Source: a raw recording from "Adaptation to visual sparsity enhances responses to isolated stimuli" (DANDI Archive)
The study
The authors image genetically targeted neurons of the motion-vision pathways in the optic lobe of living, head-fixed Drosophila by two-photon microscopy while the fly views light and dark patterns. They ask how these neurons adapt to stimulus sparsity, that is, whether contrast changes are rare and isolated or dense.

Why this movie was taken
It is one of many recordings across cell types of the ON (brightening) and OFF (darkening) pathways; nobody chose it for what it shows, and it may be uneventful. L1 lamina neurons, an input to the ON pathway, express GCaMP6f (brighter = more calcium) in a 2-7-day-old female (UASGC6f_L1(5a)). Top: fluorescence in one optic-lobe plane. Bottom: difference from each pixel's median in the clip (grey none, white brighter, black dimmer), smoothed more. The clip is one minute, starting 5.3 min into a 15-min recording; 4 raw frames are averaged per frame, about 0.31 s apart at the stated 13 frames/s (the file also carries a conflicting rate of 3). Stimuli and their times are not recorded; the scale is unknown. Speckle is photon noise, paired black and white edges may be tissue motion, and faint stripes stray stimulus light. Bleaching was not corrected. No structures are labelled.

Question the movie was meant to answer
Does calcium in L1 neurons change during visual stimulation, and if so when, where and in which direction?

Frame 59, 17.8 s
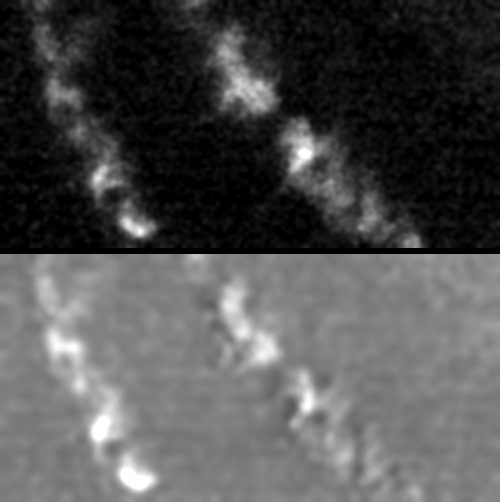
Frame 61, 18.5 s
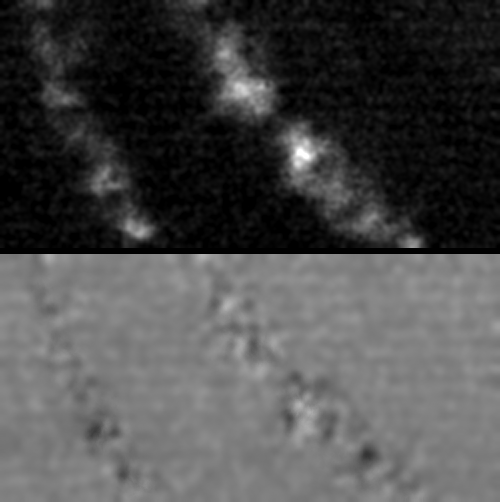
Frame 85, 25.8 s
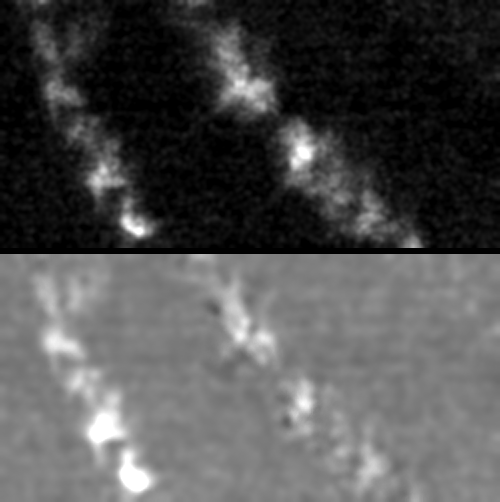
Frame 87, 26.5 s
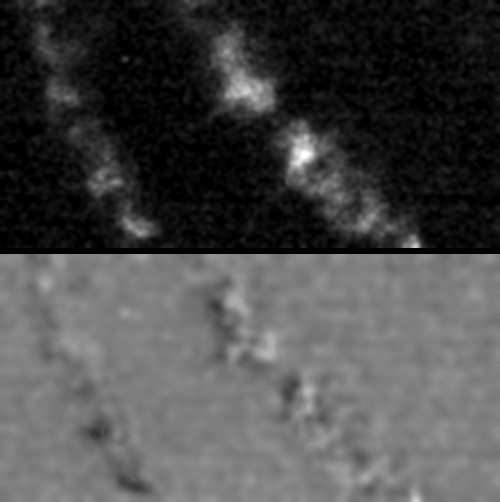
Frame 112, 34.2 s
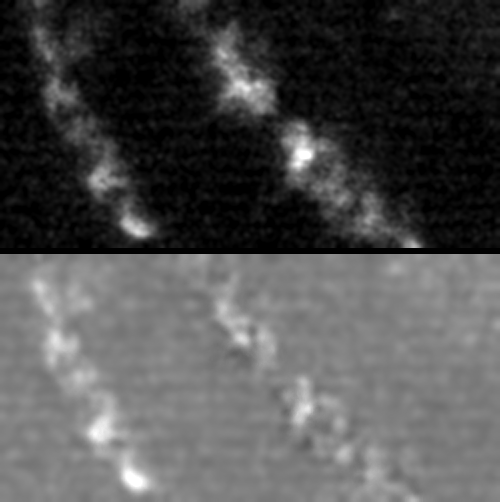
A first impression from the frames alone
One L1 layer gains more signal in absolute terms as well as in percent, so added inert fluorescence alone cannot explain the layer difference. Seen: at 17.8, 25.8, 45.2, 46.2 and 57.8 s the dimmer row gains more in the difference panel than the brighter row, although the brighter row has the higher resting signal. My notes put the gains at about 52-70% against 11-13% at 17.8, 25.8 and 45.2 s. Unresponsive fluorescence added to an otherwise equal signal would lower the percentage change but not the absolute change. Inference: the two arbors of the same cells may differ in calcium entry, clearance or presynaptic inhibition, or the brighter row may be near indicator saturation. L1 could then send different output to its two medulla layers. Notes say two other L1 flies show the same asymmetry.

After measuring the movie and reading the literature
One L1 layer's signal swings more
In one of three flies filmed, the dimmer of two rows of L1 nerve endings changed about three times more in raw signal than the brighter row; in the other two the dim row changed more in percent, but not clearly more in raw signal overall.

First, what speaks against the claim. The raw-signal difference is clear in 1 of 3 L1 flies. Over the whole minute it is absent or unclear in the other two (dim/bright 0.55-0.89 and 0.95-1.12 over eight mask and background settings), and summed over the row the bright row changes more in both. The decisive tests of cause cannot be run on these files.

L1 neurons carry contrast signals from the lamina to medulla layers M1 and M5 (established knowledge; also). The clip shows two rows of L1 arbors; that the bright one is M1 is inferred from fine fibres.

In the main movie the first reader's observation is right. The dim row gained 110, 125 and 146 raw units at 17.8, 25.8 and 45.2 s, the bright row 37, 41 and 44; as percentages, 52-70 against 12-14. Over the minute the dim row's range was 3.0 times larger (CI 2.5-3.3), stable across masks, backgrounds and thirds of the clip. With events chosen without favouring either row, the dim row gained more in 20 of 20 rises. In-plane motion is real, but after removing it the ratio is still about 2.6. Interleaved halves of one row give 1.03.

The reader's note that two other flies show the same asymmetry holds for percent (3 of 3 flies) but not for raw signal. Fast changes alone favour the dim row in rec_16123795 (1.47, CI 1.17-1.87) and neither row in rec_16123822 (1.00). Those clips are first-minute excerpts and may have had other stimuli.

Could processing have made it? Averaging four raw frames blunts peaks in both rows alike and background subtraction cannot change one row alone, so neither should create the main-fly difference (inference). A single optical plane can: it samples each layer at its own depth and labelling. Excerpting one minute could exaggerate it, and axial motion is untested.

In the main fly, inert fluorescence added to an otherwise equal signal is excluded. A floor plus less responsive indicator is not, and is my leading account, though a floor alone would have to be 56-80% of the bright row's resting signal. Indicator saturation is unlikely. A real difference between arbors in calcium handling or inhibition is open; larger C2 and C3 responses in M1 would fit but are not a test.

The nearest paper opened, PMC6845231, records L1 calcium in both layers as dF/F0; its figure may already show the percent difference. Only the raw comparison, in one fly, is left as possibly new. The source paper was not available beyond its abstract.

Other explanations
(1) Real difference between the arbors in calcium entry, clearance or inhibition: for, percent in 3 of 3 flies, raw about 3-fold in the main fly, fast raw changes 1.47-fold in rec_16123795; against, raw about equal or lower in rec_16123822, no calibration. About 25%. (2) Indicator near saturation in the bright row: predicts flattening at peaks; the bright-on-dim slope is not clearly compressive in 3 of 3 (14.2 below and 15.8 above the median; 27.9/27.0; 32.8/35.5). A uniformly shallow plateau is not excluded. About 5%. (3) Another labelled cell type in the bright row: opposite-sign frames number 0, 2 and 1 of 195 in the three movies; driver specificity not tested. About 8%. (4) Motion, focus or stray light: in-plane motion and background leave the main-fly effect; axial motion could not be tested. About 2%. (5) Rows sampling different visual-field points: every quarter of both rows shows the effect in the main fly, so unlikely there; untestable without stimuli.

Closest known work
Nearest: PMC6845231 (opened in passages). Same: L1 calcium recorded in M1 (6 flies, 99 cells) and M5 (6 flies, 103 cells), two-photon, plotted in Figure 2G-H before and after picrotoxin. Differs: dF/F0 only; the passages read do not compare amplitude between layers. I could not view the figure, which may already show the percent difference. Left as possibly new: the raw-unit comparison, clear in 1 of 3 flies. PMC8967382 (opened in passages): L1 GCaMP6f in M1 terminals; no M1-M5 comparison in the passages read. PMC13211874 (opened in passages): GABAergic C2 and C3 have larger calcium responses in M1 than in other medulla layers; no L1 layer comparison in the passages read. PMC7485980 (opened in passages): serotonin raises L1 basal calcium; says C2 synapses onto L1 in M1 and L5 in M1 and M5; no layer comparison in the passages read. PMC5818553 (opening of abstract only): GCaMP signals differ between kinds of fly motor terminal; different cells.

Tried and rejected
Display error (gamma check); display saturation; in-plane motion, which is real and accounts for up to 55% of row variance in the other flies; mask size, local glow and slow drift; local column mismatch; curvature expected of indicator saturation; lag; within-row null; systematic opposite-sign events. My first version called the raw ratio in rec_16123822 a reversal; it depends on the mask (CI 0.60-0.97 or 0.66-1.11), so I withdraw that. Haze beyond the bright row correlates only weakly with either row (0.10-0.33) and does not settle layer identity.

